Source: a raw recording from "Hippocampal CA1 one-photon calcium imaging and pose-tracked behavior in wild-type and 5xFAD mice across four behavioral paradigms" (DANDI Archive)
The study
The authors image hippocampal CA1 in freely moving mice in open fields (plain, floor-patterned or with objects) and a contextual fear task. Some experiments compare wild-type with 5xFAD mice and saline with MK-801; this is a wild-type mouse with no drug mentioned.

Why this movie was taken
The collection was made to study how CA1 cells represent place, movement, objects and context across days. Here mouse H36 (female, 8 months) is in a 44 x 44 cm arena with four fixed objects, day 3 of 4. Neurons express GCaMP6s (brighter when calcium rises), viewed by one-photon miniscope through a GRIN lens. Left: fluorescence, fixed contrast. Right: local dF/F above each pixel's 30th percentile, diffuse background subtracted, black 0 to white +38.1%; field-wide changes show only on the left. The clip is 59.43 s, starting 124 s into the session; 178 frames, each averaging 10 raw frames (about 0.34 s), so fast events are blurred. Pixels 2.53 µm; rigid motion correction; lossy compression; out-of-focus light is included. Video scoring: by the wall throughout, speed 0-1 cm/s (0 until about 52 s), motionless 1.4-3.1, 7.2-8.7 and 22.8-24.2 s; no object visits listed.

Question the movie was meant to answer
Which CA1 cells or areas change in calcium, when, and does this relate to the scored behaviour?

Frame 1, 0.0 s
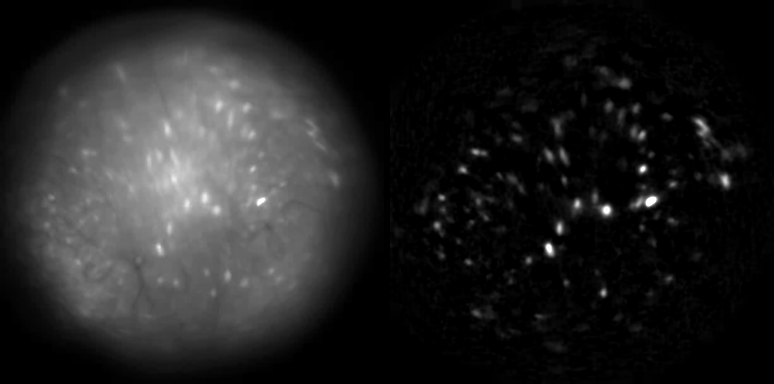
The tissue is the CA1 pyramidal layer of a living mouse hippocampus, a dense sheet of excitatory neurons crossed by blood vessels, which appear as dark branching lines because blood blocks the fluorescence. When a pyramidal cell fires, especially in a burst, voltage-gated channels admit calcium, GCaMP6s binds it and the soma brightens; pumps and buffers then clear the calcium, and with this slow indicator the glow outlasts the spikes by a second or more. In other work, only a sparse subset of CA1 cells fires at a given place during running, driven by CA3 and entorhinal input under theta rhythm. During stillness, sharp-wave ripples briefly recruit mixed groups of cells instead. Here the mouse stays by a wall and barely moves, so the recording mainly probes CA1 activity during immobility.

At the start the network is already active but unevenly so: a few somata, including three or four near the centre and just to one side of it, stand far above their own baselines, while dozens of others are modestly raised and much of the layer is quiet. The diffuse glow is probably out-of-focus neuropil and deeper cells. One frame cannot show whether these cells are rising or decaying, or whether they fired together.

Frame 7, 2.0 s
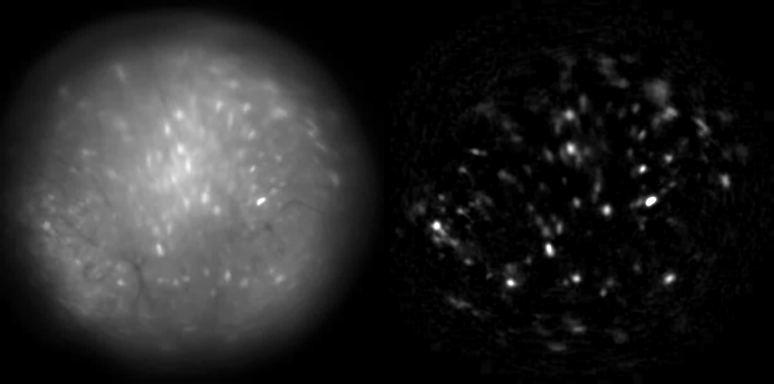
A second, mostly different group of CA1 cells switches on while the first group fades, and the whole layer begins to glow more brightly. Up to about 1.3 s, most of the initially active somata dim gradually without new peaks, as expected if they had fired earlier and calcium is now being cleared; this settles the earlier question for those cells. The brightest cell beside the centre stays at the display ceiling, so its course is hidden there.

Fluorescence across the entire field starts climbing by about 1.0 s and is about 5% up by 2.0 s, at the rim as well as the middle. Diffuse neuropil and deeper cells are the likely source, though blood flow or light level could contribute. Between 1.3 and 2.0 s, calcium also climbs in widely separated somata: one at the far edge of the layer, two above the centre and several along the opposite side of the field. A hazier patch rises too.

Such scattered, nearly joint recruitment suggests shared input rather than spread between neighbours. The somata join around the start of the motionless bout at 1.4 s, but the field-wide rise has already begun, so the bout's onset did not trigger the whole change. A sharp-wave ripple is plausible, but no field potential was recorded.

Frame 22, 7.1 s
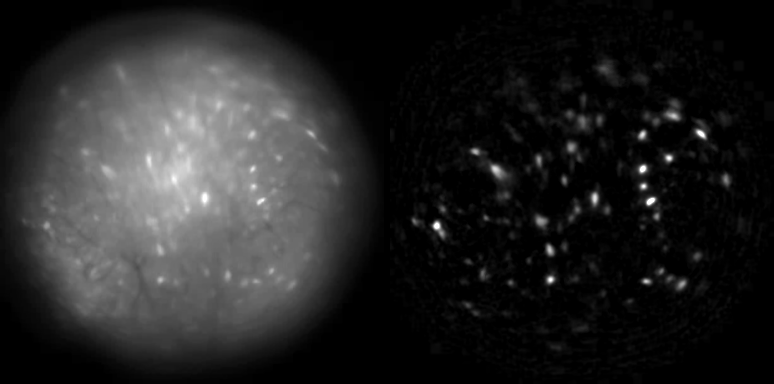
CA1 keeps handing activity from one small set of cells to another, in staggered steps rather than one burst. The field-wide glow peaks near 3.0 s, about 8% above its starting level, and has lost more than half of that rise by 6.0 s, as expected if a broad bout of neuropil or deep-cell activity has ended. Most of the cells that switched on near 2 s fade over the next few seconds as calcium is cleared. By 3.7 s new somata rise near the centre and toward one lower edge. Others follow by 4.7 to 6.0 s, including one at the far upper edge of the layer. By 7.1 s a hazy elongated cell and a soma beside the long-bright one have joined, while a nearby cell that had dimmed by 5.4 s has recovered, so it probably fired again.

The long-bright cell beside the centre still sits at the dF/F ceiling, but its raw fluorescence is falling, consistent with slow clearance, perhaps prolonged by continued spiking. The cell at the opposite edge stays bright too, probably through repeated firing.

The broad glow peaks as the 1.4 to 3.1 s motionless bout ends, but it began before that bout, and much of the later recruitment comes between bouts, which weakens a simple link to stillness. Successive ripples remain possible, but so does ongoing asynchronous firing.

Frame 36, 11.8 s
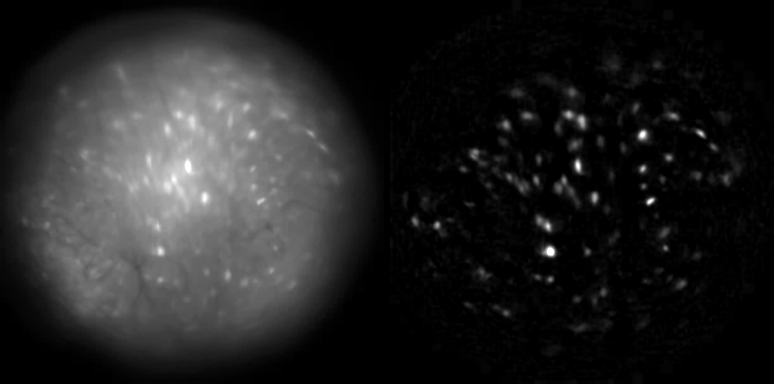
CA1 shifts its strongest activity toward the middle of the imaged layer, while many earlier cells clear calcium. By 8.7 s a string of elongated profiles, perhaps obliquely viewed somata or proximal dendrites, replaces the hazy cell noted earlier, and a soma in the upper part of the layer strengthens and then stays bright. Between 8.7 and 9.4 s a modestly active cell below the centre jumps to the dF/F ceiling, consistent with a burst, although its rounder outline allows for an overlapping neighbour. Cells above and around the centre follow by 10.1 s, another becomes bright by 11.1 s, and a pair below the centre rises by 11.8 s.

Meanwhile the far-edge cell and several somata near the long-bright cell decline. The sequence spans more than one decay time, so it needs repeated firing or fresh recruitment. The largest rises come after the motionless bout ends at 8.7 s, again arguing against activity confined to such bouts. With scored speed still zero, small postural movements, ripples or asynchronous input all remain possible.

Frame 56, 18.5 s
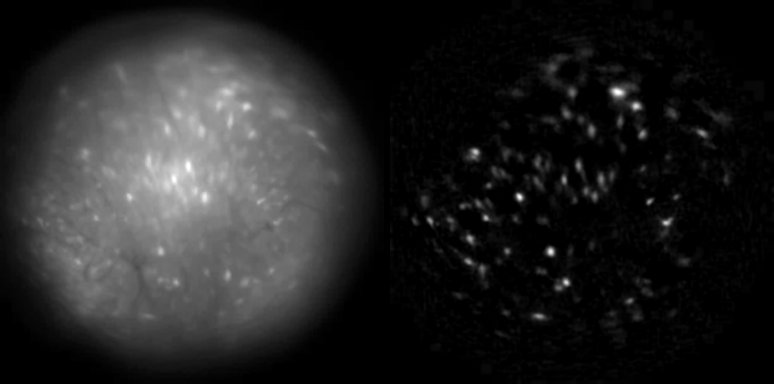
CA1 keeps turning over its active cells, with no sign of a single population burst. The pair below the centre peaks near 12.8 s and then clears calcium over several seconds. By 14.1 s a central cell and another toward one side of the layer have risen, followed by two central neighbours at 15.1 s. By 16.1 s a previously dim soma beside the centre and one lower in the field have brightened sharply, probably through bursts; the first is already decaying by 18.5 s. Late recruitment moves to the upper layer, where two neighbours rise by 17.5 s and one strengthens further, while several cells near the lower side margin join by 18.5 s.

The cell that jumped near 9.4 s fades only slowly, so a large calcium load or further spiking probably sustains it. This whole interval lies outside the scored motionless bouts, yet speed is zero, so neither locomotion nor a scored bout onset explains the turnover. Separate ripples or asynchronous input could.

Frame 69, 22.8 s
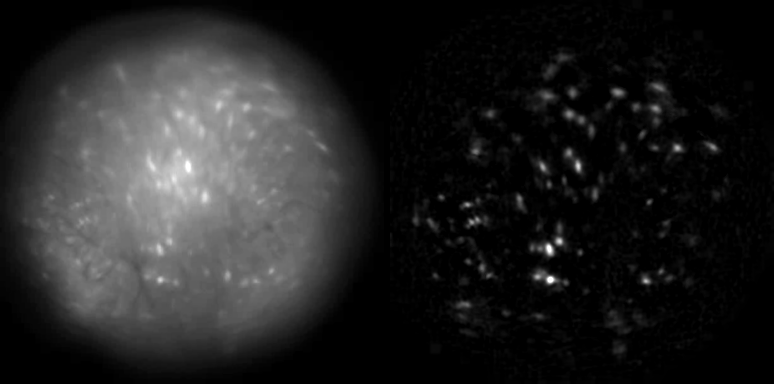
CA1 now concentrates its largest calcium rises in a few neighbouring cells below the centre, recruited one after another. By 19.8 s a bright spot there intensifies and changes from round to elongated, so an adjacent, overlapping cell has probably fired rather than the original one alone. A central soma brightens over the same interval. By 20.8 s a soma farther down and a pair toward the lower side rise; by 21.5 s that soma reaches the dF/F ceiling and another neighbour of the elongated cell switches on. Meanwhile the soma beside the centre that brightened near 16 s and the bright upper pair clear calcium.

The cluster's staggered onsets make a single local burst unlikely. It may be a chance grouping, since neighbouring CA1 place cells are no more alike in their firing fields than distant ones (PMC12933062), but local shared input is possible. Around 20.8 s the recruitment is also broader than the cluster: about 20 sites start to rise within a second, including cells near the upper side margin and a hazy upper patch, so some common drive may reach the whole layer. These rises precede the motionless bout starting at 22.8 s, so its onset cannot have triggered them. Smaller late rises beside the centre and in the upper side region continue the turnover.

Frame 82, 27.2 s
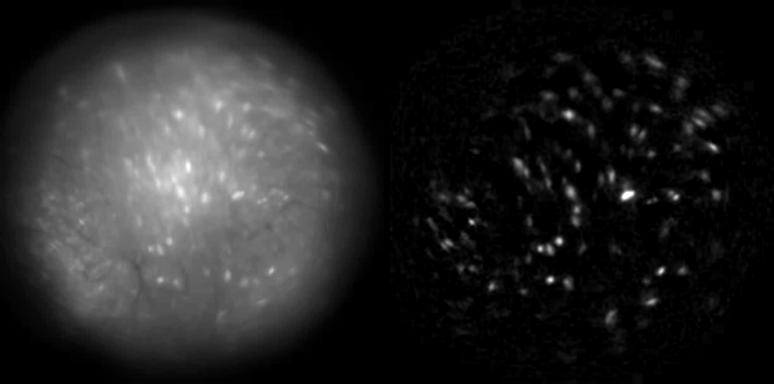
CA1 extends the cluster below the centre, then recruits cells across the rest of the layer. By 23.5 s two somata flanking the elongated cell have reached or neared the dF/F ceiling; the trio is dimming by 25.9 s as calcium is cleared. These two rises fall inside the 22.8 to 24.2 s motionless bout, but they continue a sequence begun before it, so they add little evidence for a behavioural trigger.

From the end of the bout at 24.2 s to 26.2 s, fluorescence across the whole field climbs by about 4 to 5%, probably as neuropil and deeper cells become active. Widely spaced cells then join: several around the centre and along both sides by 25.9 s, elongated profiles beside the centre by 26.5 s, and a group near the upper side margin by 27.2 s. Near 26.2 to 26.9 s about 20 sites begin rising per second, roughly twice the usual rate, so shared input is likely, whether from arousal, small body movements or ripples. The strongest rise occurs to one side of the centre, where a hazy signal present since 24.8 s becomes an intensely bright soma between 26.5 and 27.2 s. Such a fast rise suggests a burst, either from that cell or, given the changed outline, an overlapping neighbour. With scored speed still zero, locomotion cannot explain it.

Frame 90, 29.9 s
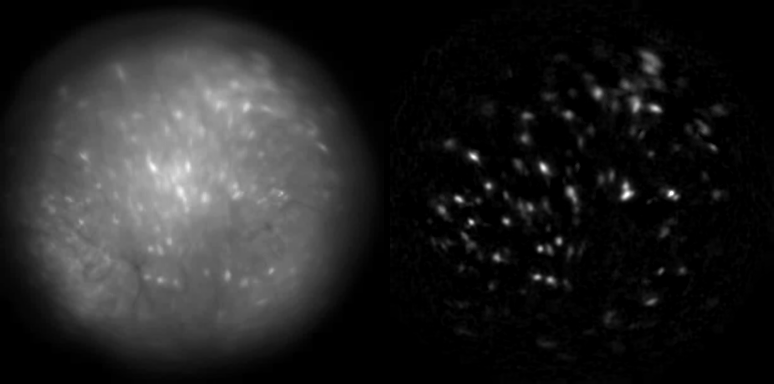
CA1 recruits another tightly timed but spatially scattered group of cells, about as large as the one near 26.5 s. Between 27.5 and 28.9 s, calcium climbs in several separate somata along one side of the layer, in a cell on the opposite side and in an upper soma, with about 19 sites starting to rise within one second. Most of the side cells rise sharply by 28.5 s, and at least one is fading by 29.5 s, consistent with brief bursts followed by calcium clearance. Their wide spacing favours shared input over spread between neighbours. A ripple, or several in quick succession, is plausible, although small unscored movements or theta-timed firing remain possible.

Recruitment still has later steps: a central elongated soma peaks from about 28.9 s, and upper cells with a hazy patch strengthen through 29.9 s. Beside the intensely bright soma, an adjoining cell switches on by 28.2 s, while the upper-margin group dims. Speed remains zero, with no scored motionless bout here.

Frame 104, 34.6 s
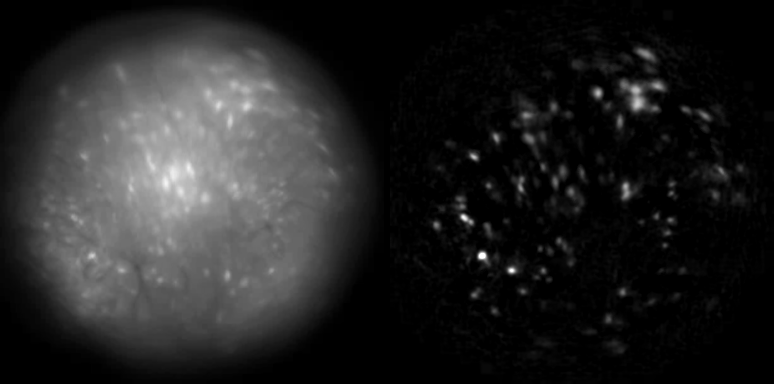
CA1 clears most of the scattered group recruited near 28.5 s, then recruits new cells in two steps. Side and central somata dim between 29.9 and 32.2 s, consistent with calcium clearance after brief firing. First, bundles of elongated profiles at the upper side margin and beside the centre rise together from about 31.6 s and are strongest around 32.2 to 32.9 s. Each bundle could be neighbouring obliquely viewed cells or one cell's soma and dendrites, so counting them as separate neurons would be risky.

The second step is broader: by 33.9 s an upper soma, several small cells along one side and others near the lower opposite margin have brightened. By 34.6 s one lower cell reaches the dF/F ceiling, two neighbours are strong and an upper cluster jumps. This spread again suggests shared input, possibly successive ripples, but its steps argue against one synchronous burst. Speed remains zero, with no scored motionless bout, so scored behaviour does not explain the change.

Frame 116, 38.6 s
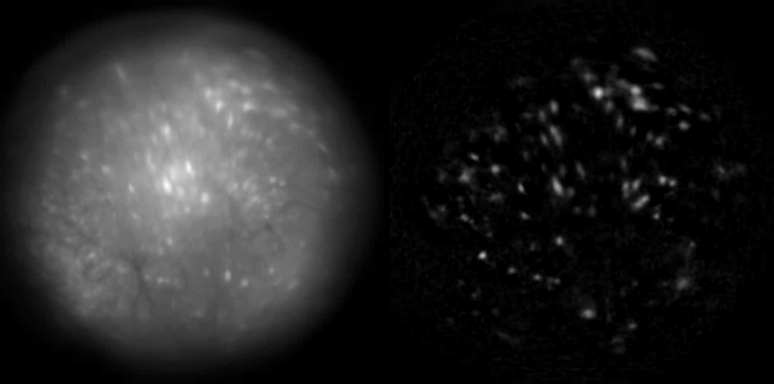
CA1 lets the 34 s group decay while adding cells one or a few at a time, then recruits a new scattered group at the end. By 35.3 s one soma in the upper cluster reaches the dF/F ceiling and two small neighbours join the row of active lower cells. The lower cells dim over the next 3 s, the brightest most slowly, consistent with calcium clearance from a larger load or some further spiking. Meanwhile an elongated upper-central cell rises from 35.9 s, and a central elongated soma rises by 37.3 s and stays active, while the round upper soma strengthens again, so it probably fired anew.

Between 37.9 and 38.6 s, calcium rises more jointly in several elongated cells beside the centre, somata farther to that side, cells near the opposite margin and a lower soma. Again, this spread favours shared input, perhaps a ripple. Stable positions elsewhere argue against tissue movement. Speed remains zero, with no scored motionless bout.

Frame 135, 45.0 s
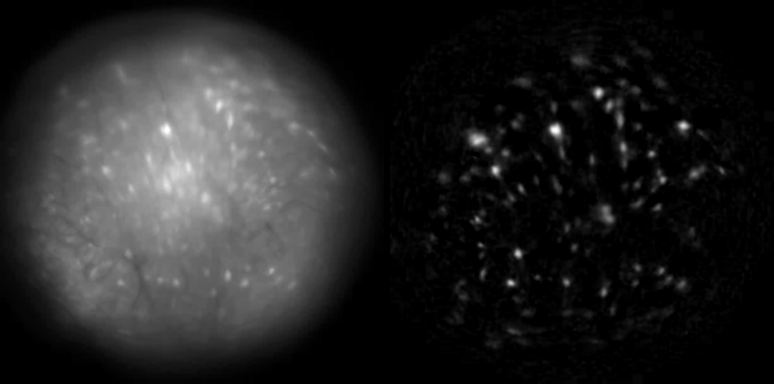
CA1 passes through a quieter phase, then recruits another scattered group. Most of the 38.6 s group dims by 40.6 s as calcium is cleared. A soma near the lower margin and elongated profiles at the opposite side, which stand out by 39.6 s, are exceptions, and the soma fades only gradually. By 41.6 s a small cell near that soma has brightened and the round upper soma has strengthened yet again, so it probably fires repeatedly.

Calcium in an upper-central soma climbs by 43.0 s and reaches the dF/F ceiling by 44.0 s, with raw fluorescence also clearly up, consistent with sustained or repeated bursting. Between 43.0 and 44.0 s, somata on one side, several lower cells and others beside the centre rise together, again favouring shared input, perhaps a ripple. By 45.0 s a hazy side cell, a diffuse patch near the centre and a chain of elongated profiles follow, so recruitment remains stepwise. Speed stays zero, with no scored motionless bout.

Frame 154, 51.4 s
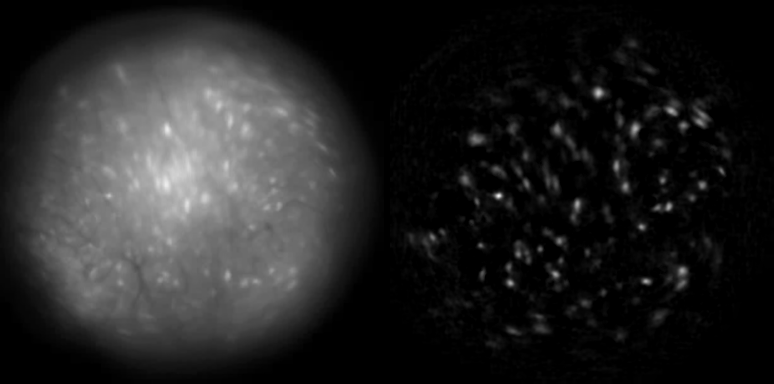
CA1 shifts from a few strong cells to broad, mostly modest recruitment just before scored speed leaves zero, at about 52 s. By 46.0 s the diffuse patch near the centre sharpens into adjoining bright profiles, and a lower-central soma reaches the dF/F ceiling as a nearby cluster switches on. That cluster later resolves into a ring of spots about 50 µm across, too wide for one soma, so it is probably several neighbouring cells. By 48.3 s another lower soma and a pair beside the centre have joined, while the upper-central soma and the 46 s group clear calcium.

From 50.4 s, faint elongated profiles strengthen around the centre; by 51.4 s cells at the upper and lower side margins and a small, sharply bright soma have followed. Shared input accompanying arousal or preparation to move is possible, as is another ripple. Slight brain motion could add to the faint streaks, but not readily to the isolated bright soma. One such coincidence cannot link this activity to movement.

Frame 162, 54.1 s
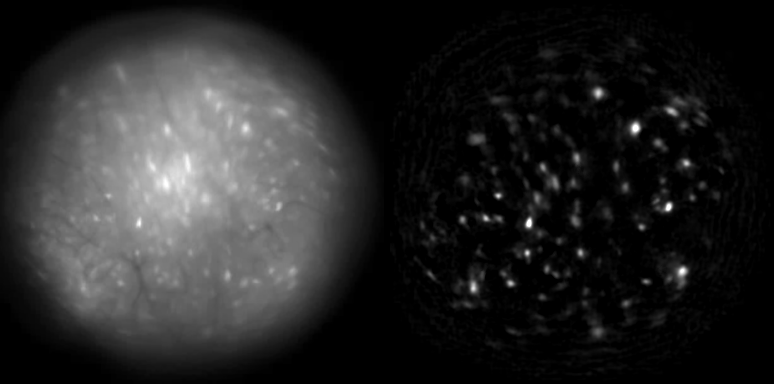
CA1 replaces the broad, modest activity seen at 51.4 s with a few strong cells, and then the whole layer starts to brighten, around the time scored speed leaves zero. Between 51.7 and 52.4 s, an upper soma and a side soma reach the dF/F ceiling, a pair of elongated profiles near the centre strengthens, and a soma-sized spot lights up inside the ring of cells below the centre. The upper soma also brightens in raw fluorescence and stays bright, consistent with a large calcium load or continued firing, while many faint profiles fade.

From about 53.1 s, fluorescence rises across the entire field, about 5% by 54.1 s, while vessels hold their positions. Widespread neuropil and deep-cell activity is the likely cause, though blood flow or light level could add to it. By 53.7 s a soma below the centre, a row toward one side and cells near the lower side margin join; the first reaches the ceiling by 54.1 s as the ring spot decays. The first step falls close to movement onset and the field-wide rise about a second after it, so input linked to movement or arousal is plausible. Similar cell recruitment, and an 8% field-wide rise near 3 s, occurred at zero speed, so movement is not required.

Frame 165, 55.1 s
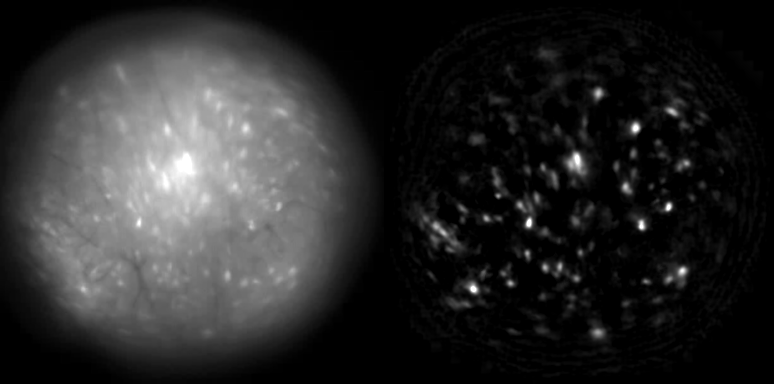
CA1 brightens as a whole and adds another scattered group, led by a strong rise near the centre. Field-wide fluorescence reaches about 13% above its 53.1 s level by 55.1 s, the largest such rise so far, and even the rim brightens by a similar fraction. This probably reflects dense neuropil and deep-cell activity, though blood flow or light level could contribute. An elongated central profile climbs steeply from 54.4 s and reaches the dF/F ceiling by 55.1 s inside a broad halo, with raw fluorescence up well beyond the surrounding rise. This fits sustained bursting with a large calcium load; the halo is probably scattered light from the same cell plus active neighbours or neuropil, so one cell need not explain it all.

Between 54.7 and 55.1 s, somata on one side of the centre, several small cells below it and a bundle of elongated profiles at the opposite margin brighten together. Beside the broad glow, this favours shared input. With mean speed at about 1 cm/s, movement- or arousal-related drive is possible, but a ripple cannot be excluded. Vessels keep their positions, so tissue movement is an unlikely cause. Meanwhile the upper soma fades slowly and the row of side cells dims, consistent with calcium clearance.

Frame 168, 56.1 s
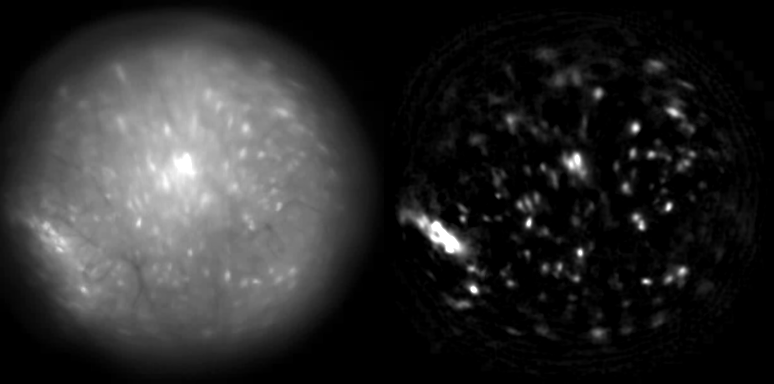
CA1 calcium now climbs strongly in one local region, unlike the scattered recruitment seen so far. The elongated profiles at the side margin, only modestly active at 55.1 s, intensify by 55.4 s and merge at the dF/F ceiling by 56.1 s, as a fainter signal extends farther toward the edge. Raw fluorescence rises too, while nearby vessels stay in place, so tissue movement now looks an unlikely main cause of this bundle's brightening.

The region spans well over 100 µm, too large for one soma. It probably includes several neighbouring cells, or somata with their dendrites, plus neuropil and scattered light. The rise over about 1 s suggests sustained local bursting or a slowly spreading calcium event; astrocytes or abnormal local excitation cannot be excluded.

Elsewhere, a neighbour of the bright central profile joins by 55.4 s, and a small soma below the centre brightens by 56.1 s. Slight movement alone does not readily explain such a local rise.

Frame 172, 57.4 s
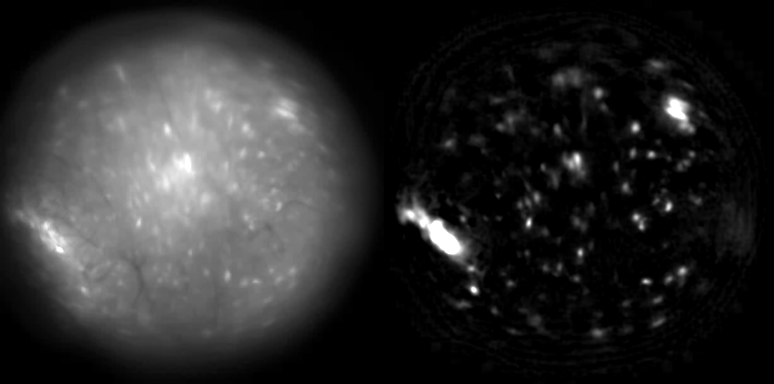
CA1 sustains the strong local calcium event at the side margin and begins a second, smaller one near the opposite upper margin, while most other active cells clear calcium. The first region fills in at the dF/F ceiling by 56.7 s and stretches nearly 190 µm along the margin by 57.4 s, as its extension toward the edge strengthens and raw fluorescence still climbs to about double its earlier level. That continued rise needs ongoing calcium entry or release, so one brief burst is unlikely.

In the second region, one soma was already active; a hazy neighbour appears by 56.4 s, intensifies by 57.1 s and merges with it at the ceiling by 57.4 s. This suggests overlapping cells, perhaps with neuropil, firing repeatedly, although astrocytes remain possible. Lens distortion near the edge may also stretch these profiles. A third, much fainter and blurred patch brightens at the side margin facing the first event, probably a deep or out-of-focus source.

The central pair and the small soma below it dim in place, arguing against a general focus shift. The two strong local rises start over 1 s apart, so shared drive is uncertain. Mean speed has returned to zero from 56 s, so movement offers no clear explanation for their growth.

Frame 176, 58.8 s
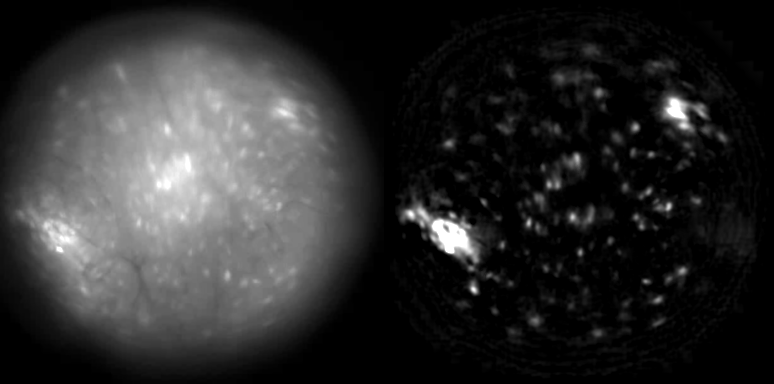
CA1's large calcium event at the side margin now spreads inward and resolves into many active elements. The original core stays near the dF/F ceiling until 58.1 s; by 58.4 s it turns patchy while small spots appear on its inner flank, and by 58.8 s these have strengthened and merged into a wider, mottled region. Dimming in parts of the core and in the extension toward the edge, as the inner flank rises, suggests successive recruitment of neighbouring somata and processes rather than uniform brightening.

Until 58.1 s the inner border creeps by only micrometres; a strip about 35 µm wide then lights up within about 0.7 s, nearly at once across its width. This is slow for ordinary synaptic spread. CA1 with virally delivered, synapsin-driven indicators can develop confined calcium waves 200 to 300 µm across that move at 5 to 25 µm/s (PMC11265795). The size and creep fit such an abnormal wave, but the sudden jump is faster and this mouse's vector used a different promoter, so astrocytes or serial bursting remain alternatives.

The opposite event persists, with a fainter outward neighbour. From 57.8 to 58.8 s the whole field also brightens by about 5%, and faint profiles rise around and below the centre, so broad drive may be returning; a vessel on that side blurs, so slight focus change may contribute there.

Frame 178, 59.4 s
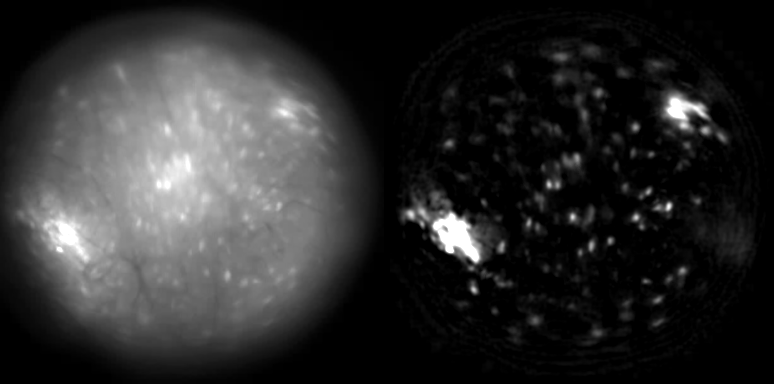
CA1's side-margin calcium event is still growing as the clip ends. Its mottled core refills to the dF/F ceiling, raw fluorescence over the inner flank rises from about 70% to 100% above its earlier level, and the bright front lengthens along that side. Diffuse signal also strengthens ahead of the front and above the core, probably neuropil or deeper processes plus scattered light, while a small soma just beyond the front brightens. The renewed rise shows that the earlier patchiness was not the start of termination. This progressive recruitment fits a slow local wave better than one brief burst, though serial neuronal firing and astrocytes remain possible.

At the opposite upper margin, the second event also extends outward as neighbouring profiles strengthen, and the blurred patch at the facing side margin persists. Most central somata change little, and one below the centre brightens beside an active neighbour; the field-wide glow holds steady, so this last growth is regional. The first event began while mean speed was about 1 cm/s, the second grew mainly while it was zero, and both expand as it returns to about 1 cm/s. With so little movement, and without a local field potential, this clip cannot link them to movement.

